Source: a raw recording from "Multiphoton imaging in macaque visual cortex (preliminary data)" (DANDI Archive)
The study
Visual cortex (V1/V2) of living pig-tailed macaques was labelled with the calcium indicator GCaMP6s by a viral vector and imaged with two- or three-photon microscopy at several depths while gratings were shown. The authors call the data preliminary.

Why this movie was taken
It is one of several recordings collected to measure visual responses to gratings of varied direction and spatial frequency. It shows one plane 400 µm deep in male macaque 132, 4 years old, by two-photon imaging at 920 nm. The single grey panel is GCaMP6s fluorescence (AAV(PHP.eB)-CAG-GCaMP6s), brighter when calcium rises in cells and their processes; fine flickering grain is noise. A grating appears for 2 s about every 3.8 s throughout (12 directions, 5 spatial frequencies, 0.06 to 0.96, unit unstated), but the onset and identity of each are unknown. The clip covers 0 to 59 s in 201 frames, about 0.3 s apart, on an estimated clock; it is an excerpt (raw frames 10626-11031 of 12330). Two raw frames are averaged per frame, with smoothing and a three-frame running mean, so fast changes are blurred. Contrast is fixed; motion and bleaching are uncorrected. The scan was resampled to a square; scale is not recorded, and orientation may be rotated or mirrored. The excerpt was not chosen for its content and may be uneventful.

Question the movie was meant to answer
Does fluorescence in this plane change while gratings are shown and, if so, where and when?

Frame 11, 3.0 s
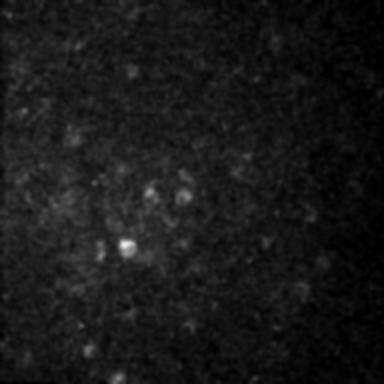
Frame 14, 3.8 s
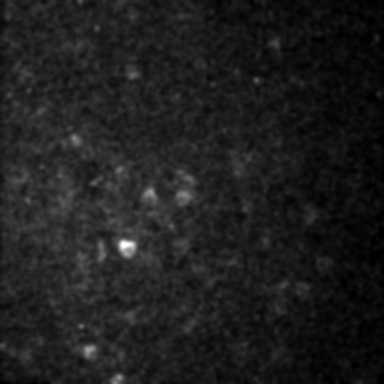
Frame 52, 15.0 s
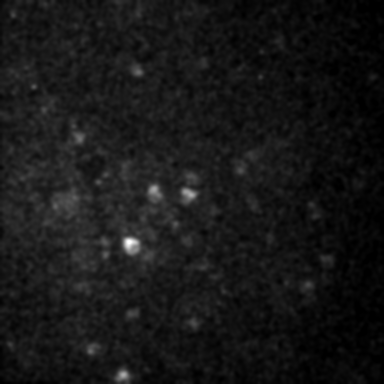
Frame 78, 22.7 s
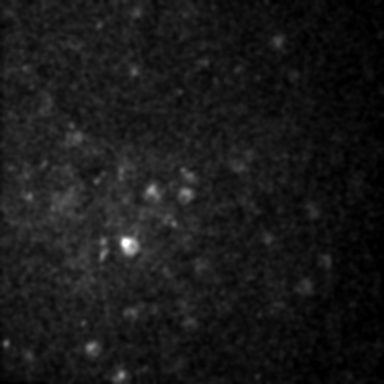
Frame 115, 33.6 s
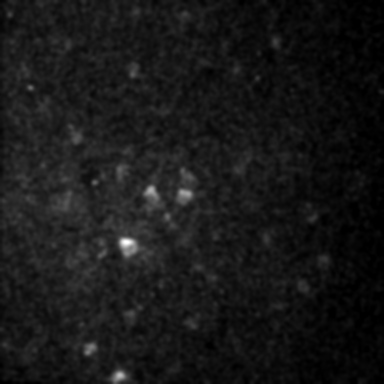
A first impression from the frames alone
A group of cells brightens together in two events about 19 s apart, including a neighbour that is otherwise almost invisible. Seen: at 10.0 and 28.6 s the edge soma has a second bright profile at its side, the lowest soma is bright, and the partner is near its brightest. The side profile is not evident in the sampled frames at 5.0, 25.1 or 59.0 s, although the edge soma is bright then. A general rise in light therefore does not predict it. Inference: these may be similarly tuned or connected cells driven by the same or a similar grating. Two events cannot separate shared tuning from shared arousal or a matching focal position.

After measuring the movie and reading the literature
A hidden profile lights up in two trials
In a monkey's visual cortex, a small, almost invisible profile lit up in only 2 of 15 stimulus cycles, each time while three other cells were also bright, but those three brightened in other cycles too, so the movie does not show a fixed group of cells.

The test that would settle the interpretation, responses to identical gratings, cannot be run, because the stimulus log is not aligned and the excerpt holds two events. What follows separates what is seen from what is guessed.

Seen: beside a soma near the lower edge lies a profile that is almost dark for most of the minute. It brightens in 2 of 15 stimulus-rhythm cycles, at 10.0 and 28.3 s, about 10 and 9 robust deviations above baseline, and stays below 23 units otherwise against 69 and 58 in the events. A search that knew nothing of the claim found the same site with the same two events. The adjacent soma is as bright at 4.7 and 24.8 s without the profile, so this is not spilled light. In 24 of 24 frames with the same lateral position it is absent. Removing shift and landmark signals leaves both events 10 SD or more high. Focus is less certain: no frame outside the events matches the landmarks well, so depth is not fully controlled.

The group claim is weaker. The three named somata do rise both times, with onsets agreeing within the blur of the movie. They also rise together, without the profile, at about 24.6 s, and the partner rises as strongly at 58.6 s. By one common threshold the lowest soma passes in both events, the adjacent soma in one, the partner in neither. After landmark correction the partner's rises are no larger than in other bright trials. Two small spots each belong to mainly one event. The partner is also far across the field from the others.

A hint that the whole field behaved alike in the two trials, ranking first of 105 pairs, vanished after removing brightness and shift, falling to rank 101. It therefore does not support a repeated grating.

Untested: the cause. Similar gratings driving overlapping preferences, with the profile the most selective, is the simplest account, at about 55%. A shared state change is a serious rival at about 30%, since both events are among the five brightest trials, though the other three lack the profile. Connections cannot be addressed. The profile may be a soma or a dendrite.

Averaging could align onsets but not create the profile; the excerpt is about 3% of the recording, so its rarity is only local.

Neither account is new. Nearby macaque V1 neurons share spatial frequency preference more than chance (PMC7738493), and selective, mostly quiet cells are well described (PMC5953536). No source paper was found and the record reports no results. The same cells cannot be identified in the three other movies opened.

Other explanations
1. Shared arousal or network state on top of stimulus responses (about 30%). For: both events are among the five brightest field trials; brightness explains most of the field's likeness. Against as the sole cause of P: P is absent in the 3 other bright trials, all brighter than event 2 and also brighter than event 1 (39.4, 41.4, 46.1 against 37.6 and 33.5).
2. Focus or position change (about 10% for P; probable contribution to L and T). For: neither event has a good landmark match outside the events (nearest distance 1.44 and 1.13 against a typical 0.66), so depth is not fully controlled, though landmarks may themselves respond. L correlates -0.55 with dx, -0.70 with the doublet and -0.60 with the brightest soma. After regression on image components L and T are only 1.2 and 0.2 SD in event 1, 4.0 and 4.4 in event 2; with landmarks L is 2.9 and 5.3, T only 1.7 and 2.3, no more than T's 1.9 at 24.8 and 58.7 s. Against for P: nearest landmark frames show P of 14 or less, and lateral matches 17 or less.
3. Spill from E (under 2%): E is as bright without P.
4. Direct connection as the cause (under 5%): untestable with 2 events at this time resolution.

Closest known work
Nearest: PMC7738493 (passages read). Two-photon GCaMP6f in anesthetized macaque V1; close neuron pairs share preferred spatial frequency and receptive-field properties more than chance. Same: grating preferences shared between cells. Differs: fitted tuning over many trials with known stimuli. Left as new here: nothing general, only this one profile's two events.
PMC5953536 (passages read): awake macaque V1 layer 2, GCaMP5; about 0.5% of neurons respond above half maximum to any natural image. Same: selective, mostly quiet cells. Differs: natural images, known stimuli.
PMC8055908 (passages read): macaque V1 colour-responsive cells form tight clusters with substructure. Same: local co-active cells with distinct tuning. Differs: stimulus and indicator.
PMC4725109 (abstract only): what determines noise correlations in anesthetized cat V1; names the alternative not testable here.

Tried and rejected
- Spill from E and lateral movement as the cause of P: rejected. Focus: unlikely, not fully excluded.
- Whole-field brightening as the sole cause: rejected for P by the trials at 4.7, 24.8 and 58.7 s.
- A fixed ensemble: rejected in its strict form.
- Field likeness as evidence of a repeated grating: withdrawn after correction for brightness and shift.
- Positive control: the same search recovers the bright process at 36.9 and 41.6 s.
- Processing: the running mean and smoothing blur and could lengthen events or align onsets, but cannot create a profile in two separated periods. Single-plane imaging can hide or reveal an out-of-plane cell. The 59 s excerpt is about 3% of the recording (406 of 12330 raw frames), so "only twice" holds for this clip alone.
- Which grating was shown: not recoverable.

